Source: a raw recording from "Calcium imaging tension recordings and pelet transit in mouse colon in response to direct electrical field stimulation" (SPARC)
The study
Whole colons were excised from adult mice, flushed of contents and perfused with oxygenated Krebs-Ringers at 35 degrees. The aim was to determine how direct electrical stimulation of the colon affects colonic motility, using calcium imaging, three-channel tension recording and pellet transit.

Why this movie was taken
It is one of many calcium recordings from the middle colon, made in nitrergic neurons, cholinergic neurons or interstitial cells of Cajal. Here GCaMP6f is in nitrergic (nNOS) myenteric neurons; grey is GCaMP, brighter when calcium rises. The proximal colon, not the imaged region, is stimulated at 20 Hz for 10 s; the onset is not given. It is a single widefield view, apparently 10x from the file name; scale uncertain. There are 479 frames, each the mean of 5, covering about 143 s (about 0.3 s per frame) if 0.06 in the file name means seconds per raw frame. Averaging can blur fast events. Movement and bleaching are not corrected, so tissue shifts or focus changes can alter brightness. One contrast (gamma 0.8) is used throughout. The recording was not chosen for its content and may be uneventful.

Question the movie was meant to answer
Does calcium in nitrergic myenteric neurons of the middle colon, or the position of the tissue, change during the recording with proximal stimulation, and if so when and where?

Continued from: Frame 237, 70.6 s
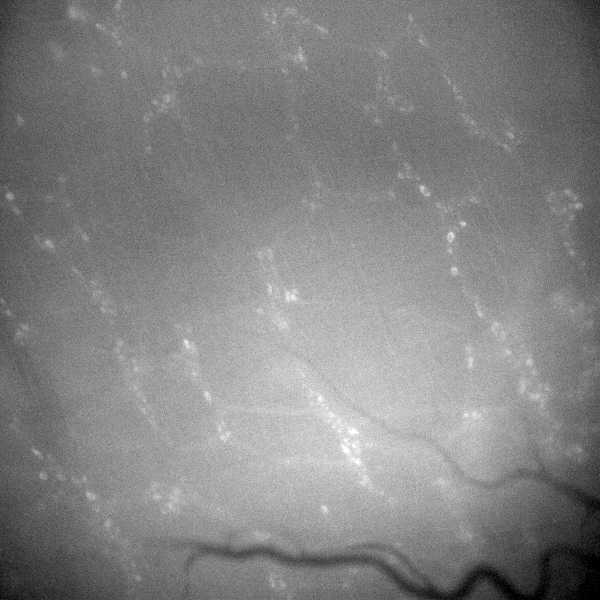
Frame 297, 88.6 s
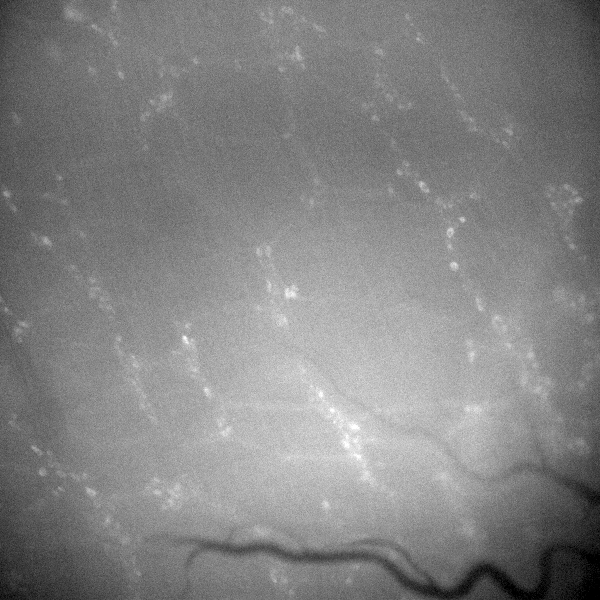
The colon wall is close to rest and the nitrergic network stays quiet for these 18 s. The plexus and vessels creep only about half a cell body in the direction they were already coasting, mostly before 80 s. The spacing within and between ganglion chains hardly changes. Slow settling of a passive, viscoelastic wall, or a little residual muscle relaxation, would explain this better than a new contraction.

No ganglion or fibre tract brightens progressively, and nothing resembles the plexus-wide calcium rise near 36–40 s. In this steadier tissue that absence is fairly reliable, although sparse or brief firing could be missed. The response thus looks like one calcium transient followed by a limited bout of movement, without strong recurring activation so far.

Many neurons and the finer vessel soften or dim slightly together, pointing to focus drift and bleaching. One neuron in the thicker-side chain again shows a clear ring of cytoplasm around a dark nucleus, but without a calcium rise.

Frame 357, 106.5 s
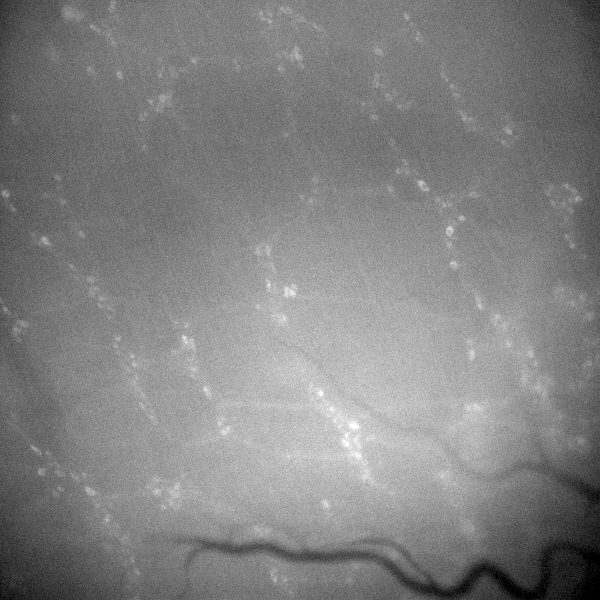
The colon wall is now almost at rest and the nitrergic network stays quiet. Neurons and vessels shift by less than half a cell body over these 18 s, and the spacing within and between ganglion chains holds. The slow settling seen before 80 s has thus nearly ended. The muscle is holding a steady length, though stillness alone cannot tell relaxed muscle from constant tone.

No ganglion or fibre tract brightens progressively. The earlier plexus-wide calcium rise has therefore not recurred in the roughly 40 s since the tissue steadied, which fits a response tied to one stimulus better than a self-renewing rhythm, although sparse firing could be missed. The brightest ganglion stays bright without a clear rise or fall, so much of its signal is probably resting GCaMP, dense labelling and bright background.

The ring-shaped neuron looks more filled while nearby cell bodies soften and faint fibres show slightly better, again favouring a small focus drift over calcium entry.

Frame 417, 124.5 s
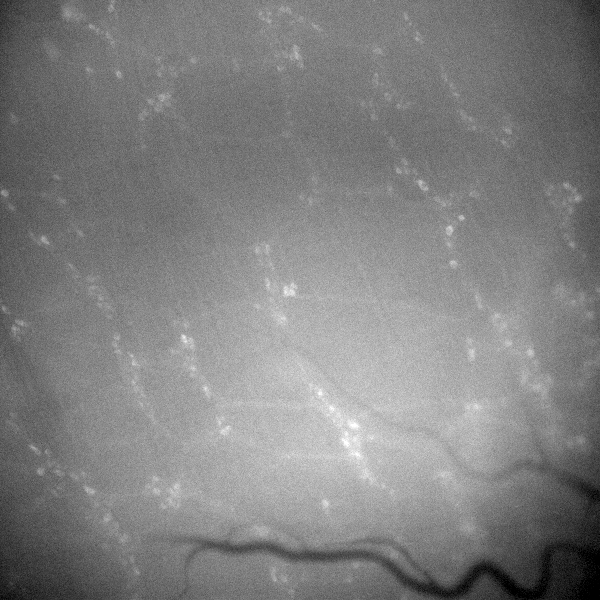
The nitrergic network stays quiet and the colon wall stays at rest. Neurons and vessels shift by only a small fraction of a cell body over these 18 s, and spacing within and between ganglion chains holds, so the slow settling has essentially finished. The muscle makes no visible contraction or rebound.

No ganglion or tract brightens progressively, which extends the quiet to nearly a minute in steady tissue and strengthens the case that the calcium rise near 36–40 s was a single response to stimulation. A spontaneous event with a long interval remains possible, and sparse firing could still be missed.

Many cell bodies dim or soften slightly, the ring-shaped neuron among them, while the thin fibres beside the brightest ganglion and between chains show a little better. Rising calcium would be expected to brighten cells and fibres together, as before, so this opposite trend probably reflects slow focus drift within the wall, plus bleaching.

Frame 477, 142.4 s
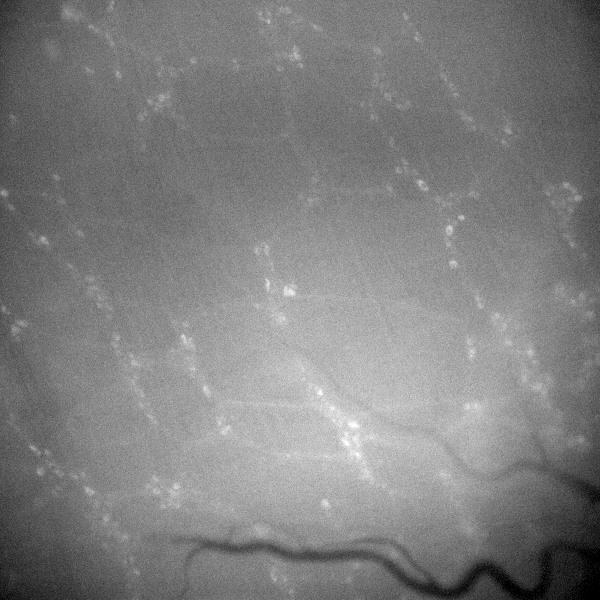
The nitrergic network and the colon wall both stay quiet to the end of the recording. Neurons and vessels hold their positions to within a small fraction of a cell body, and spacing within and between chains does not change, so the muscle keeps a steady length.

No ganglion or tract brightens progressively. The fibres linking the chains and running beside the brightest ganglion look slightly clearer, and a few neurons on the vessel's thicker side show dark nuclei again, but most cell bodies do not brighten. That mixed pattern fits slow focus drift better than calcium entry.

Over about 142 labelled seconds, this region thus showed one plexus-wide calcium rise, peaking near 40 s and ending near 49 s, and one main bout of movement, at 50–65 s. The movement began just after the calcium's last step down, which probably marked the end of stimulation, and this fits rebound from inhibition. Without cholinergic and muscle signals its cause is not proven, and sparse firing could still be missed.

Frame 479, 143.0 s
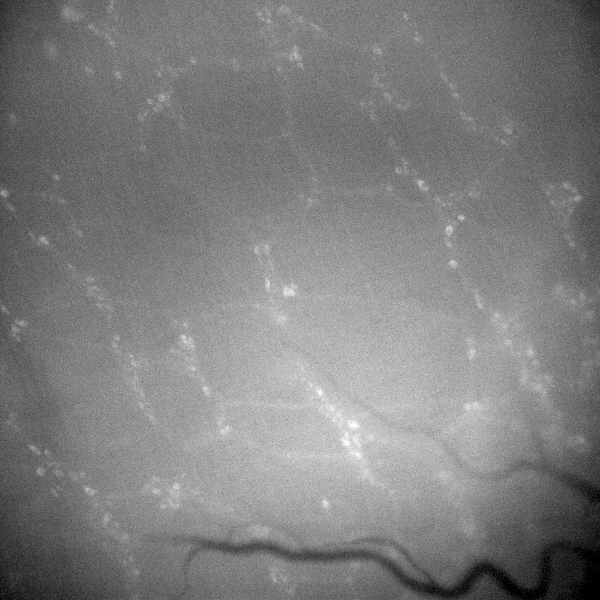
The nitrergic network and the colon wall remain quiet over these last 0.6 s. The ganglia, the branching vessel and the finer vessel beside the brightest ganglion all hold position, so the muscle neither contracts nor relaxes visibly. Some cell bodies look slightly softer and a few thin fibres slightly clearer at 143.0 s, but the differences are small and mixed. They fit a slight focus change or noise better than calcium entry, which near 36–40 s brightened tracts and many neurons together.

The interval is too short to say much by itself: the earlier rise took about two seconds to develop, so only its first hint could appear here, and none does. It simply leaves the recording ending with the plexus unrecruited and the wall at a steady length, which does not tell us whether that length reflects relaxed muscle or constant tone.

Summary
Nitrergic neurons of the myenteric plexus release nitric oxide when calcium enters during firing, which is known to relax colonic muscle. Here no strong calcium rise occurred until about 36.5 s. Calcium then rose across the visible plexus, in fibre tracts and the first cell bodies almost together. It peaked near 40 s and fell, quickly until about 45 s and then more slowly, with a last step down at 48.7–49.3 s, while the wall barely moved.

By 50.0 s the wall had jumped. Neighbouring ganglion chains crowded, then separated from 54 s; from 59 to 61 s the central chains shortened, then lengthened. Muscle contraction and relaxation probably contributed, but by 57 s chain spacing was within a few percent of its earlier value although the plexus remained four to six cell bodies displaced, so pulling by neighbouring colon probably mattered too. The wall coasted almost to rest by 65–67 s and ended within about half a cell body of its starting position. No second strong calcium rise was evident.

Times are as labelled, at 0.06 s per raw frame, and are probably about a fifth too long. Two other nitrergic recordings and one cholinergic recording of this dataset show the same rise and last fall at nearly the same frame numbers, about 41 frames apart. That is 10 s at 0.05 s per raw frame, and the rise then starts near 30.5 s. It matches a published protocol with 20 frames per second and a 10 s, 20 Hz train delivered at 30 s (PMC11937701). On that clock the movement begins about 11 s after stimulus onset.

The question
Largely answered. Nitrergic calcium changes: the frames from 35.9 to 38.3 s show fibres and many cell bodies brightening throughout the visible plexus while the tissue holds still, so neither movement nor focus explains it. Calcium has largely declined by 48.2 s, with a remnant lost by 49.3 s. Tissue position changes just afterwards: 50.0 s shows the sudden movement, 55.6 s the displaced plexus, 59.2–63.1 s further movement, and 70.6 s the near-return.

The shared timing across recordings makes proximal stimulation the probable trigger, although this movie carries no stimulus mark and no front was resolved. Calcium during the fastest movement cannot be judged: the whole field also glowed about 15 percent brighter, which tissue thickening or focus could explain. Between movements, at 57–59 s, the tracts were close to their resting brightness. The movement could be rebound, but also mechanical pull.

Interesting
1. Fibre tracts climbed about 0.3 s ahead of the average responding cell body, though both started near 36.5 s. Spikes may arrive along long axons and then recruit local neurons, or thin fibres may simply load with calcium faster. The lead is small, about one averaged frame. Unaveraged recording, synaptic blockers and tetrodotoxin would test this.

2. Calcium began falling from about 40 s, well inside the likely stimulus train, and a few cell bodies stayed bright at 48.2 s. Spikes may have failed during a continuing train, with some neurons firing longer or clearing calcium more slowly. The differences are moderately certain; softer focus could exaggerate them. A logged stimulus, motion-corrected traces and intracellular recording would distinguish these possibilities.

3. Large movement began one to two seconds after the last calcium step, with distortion that became mainly across the chains, then, from 59 s, along them. This could reflect rebound with longitudinal, then circular, muscle contraction, the order reported for neurogenic contractions in this region (PMC11937701). That study also found most nitrergic neurons falling silent just before contraction and others switching on after it began; the second group was not seen here and motion could hide it. The sequence is clear, the interpretation moderate at best. Repeated trials with synchronized tension, a wider view, nitric oxide synthase inhibition and muscarinic block would test it.

